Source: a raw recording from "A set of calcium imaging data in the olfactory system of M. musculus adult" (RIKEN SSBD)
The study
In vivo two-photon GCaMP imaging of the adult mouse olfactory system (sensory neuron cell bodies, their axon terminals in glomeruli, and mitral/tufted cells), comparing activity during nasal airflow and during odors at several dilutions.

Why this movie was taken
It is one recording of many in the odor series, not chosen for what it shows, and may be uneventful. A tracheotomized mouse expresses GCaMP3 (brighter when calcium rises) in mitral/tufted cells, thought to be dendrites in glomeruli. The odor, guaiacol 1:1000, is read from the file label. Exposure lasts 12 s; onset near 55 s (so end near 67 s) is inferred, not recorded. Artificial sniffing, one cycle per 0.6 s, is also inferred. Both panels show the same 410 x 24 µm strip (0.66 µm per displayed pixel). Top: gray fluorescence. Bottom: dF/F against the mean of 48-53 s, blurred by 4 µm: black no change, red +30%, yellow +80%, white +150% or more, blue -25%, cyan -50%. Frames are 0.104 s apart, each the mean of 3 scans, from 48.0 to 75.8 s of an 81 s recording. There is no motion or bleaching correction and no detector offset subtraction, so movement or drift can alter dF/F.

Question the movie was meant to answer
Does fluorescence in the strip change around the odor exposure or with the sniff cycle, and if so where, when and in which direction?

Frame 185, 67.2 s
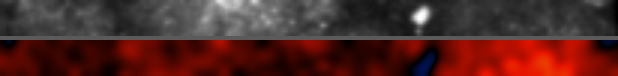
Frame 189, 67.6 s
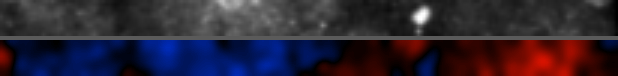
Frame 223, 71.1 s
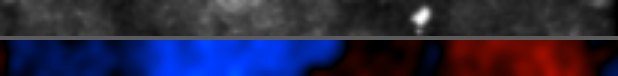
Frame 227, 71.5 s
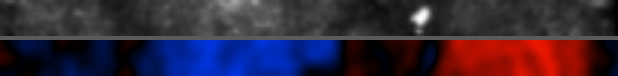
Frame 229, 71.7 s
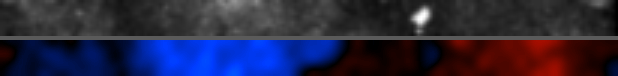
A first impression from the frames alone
Central depression and the strongest glomerulus's new pulsing begin at the same moment. Seen in frames and notes: both changes start at about 68.4 s, roughly 1.7 s after the last odor pulse, in opposite directions. A shared start suggests one event rather than two slow recoveries. Inference: a weak late guaiacol exposure could drive only the most sensitive glomerulus while suppressing the central one through lateral inhibition, so that weak odor would have the opposite effect on the central tufts from strong odor. A change in airflow when the valve switches back is the main artefact to exclude.

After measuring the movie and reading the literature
After odor ends, one glomerulus pulses, another dims
In four of four repeats, about one to two seconds after an odor stopped, the most responsive spot in one strip of mouse olfactory bulb began pulsing with each artificial sniff while a neighbouring spot dimmed and pulsed less; the two changes started within about one sniff of each other, but whether they share a cause is untested.

First, what could not be tested: nasal flow, odor concentration, blank trials and dilute guaiacol. The cause is therefore open, and the coupling tests that could be run did not support a direct link.

The strip holds a left glomerulus, a broad central one that pulses with each artificial sniff before odor, and a right one that barely pulses at rest but responds most strongly to guaiacol. In four of four trials, all of this same strip, the right glomerulus nearly misses two sniffs after odor, then pulses again with a first clear peak 13.3-13.4 s after odor onset. Its amplitude rises from 0.036 to about 0.2, four to six times pre-odor. In four of four trials the centre then falls to about -25% and keeps 24-40% of its pulse.

How simultaneous? Right onset fits at 12.55-13.0 s whatever the window. Centre onset depends on the fitted shape; its sniff average starts falling from 12.4-12.6 s, and a simulated smooth decline without any discrete start also yields a fitted onset. Coincidence is therefore safe to about one sniff, and the centre may lead. It also develops more slowly. The reader's 68.4 s is the first right peak, slightly after onset.

Movement, focus or display did not produce it: drift is smooth and at most 0.9 µm, the blob is steady, and signs are opposite. Averaging three scans limits timing to 0.1 s and sniff averaging blurs it by one cycle, but neither creates opposite changes. A general loss of airflow is unlikely: an adjoining edge region keeps 94-102% of its pulse, though retention grades across the neighbouring tissue.

One reading is that traces of odor drive only the right glomerulus while inhibition suppresses the centre. The centre's odor-like pulse timing fits. Against it, right pulsing predicts centre depression in neither cycles nor trials, and the right pulses' late timing also matches that glomerulus's own airflow response. Two separate after-effects of odor offset explain nearly as much, and I rate them about equal to a shared cause.

The nearest paper I opened reports mitral/tufted glomeruli suppressed at low and excited at higher concentrations; early glomeruli can suppress later ones. What remains as new is the paired post-odor switch acting on airflow-driven pulsing, in one glomerular pair. The likely source paper, cited in a check, could not be read. A nose-side odor trace with dilute and blank trials would decide.

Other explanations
1. Two separate after-effects locked to odor offset (centre: post-odor inhibition or adaptation continuing its decline during odor; right: recovery from adaptation). About 40%. For: centre slower, may start earlier, no cycle or trial coupling; a no-hinge decline can mimic a fitted onset. Against: starts within about one sniff in 4 of 4, though trials locked to the same clock are not independent tests of a shared cause.
2. Valve flow or pressure step alone. About 10%. Against: edge region x116-132, airflow-pulsed before odor, keeps 94-102% of its pulse while centre keeps 24-40% (4 of 4); a simple flow drop would not raise right pulsing 4-6 times. For: flow sensitivity may differ by receptor; no flow trace; intermediate regions keep 44-80%, a gradient rather than a clean border.
3. Right glomerulus's own airflow response enhanced after strong odor, without residual odor. About 15%; it overlaps rival 1. For: late lag near pre-odor lag. Against: two nearly silent sniffs while airflow continues.
4. Motion, focus, bleaching, display. Under 3%: smooth sub-micron drift, flat blob, opposite signs, glomerulus-shaped maps.

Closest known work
Nearest opened: PMC11908152 (passages): mitral/tufted glomeruli over a concentration range, including ones suppressed at low and excited at higher concentration, explained in a model by intra- and interglomerular inhibition. Same: the sign inversion proposed here. Differs: awake mice, separate odor steps. Left as new: a paired change after odor offset, including loss of airflow-driven pulsing in one glomerulus.
PMC12236928 (passages): early glomeruli suppress mitral/tufted cells of later ones. Same mechanism proposed; differs: within-sniff, optogenetic.
PMC6397952 (passages): mitral/tufted cells signal concentration decrements; differs: spike counts, no paired glomeruli.
PMC13116878 (passages): airflow-driven basal glomerular activity; no post-odor result in those passages.
PMC5719977 (passages) and PMC10957668 (no match): nothing matching seen.
PMC3578271, PMC6367436, PMC4972542: listings only, not opened.

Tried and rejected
Sniffing stopped or airflow fell everywhere: rejected. Motion, focus, bleaching: rejected. Right-to-centre coupling by cycle or trial: no consistent relation. Onset covariance: uninformative, four nearly identical onsets. Late right phase as proof of weak odor: rejected. My first claim of agreement within half a sniff: withdrawn to about one sniff, because centre onset depends on fit shape and window and a smooth no-hinge decline mimics it. Pre-odor and in-odor windows improve less with a hinge (fit gain 0.03-0.59, against 0.50-0.66 at the event in the same-length window), so they overlap slightly.

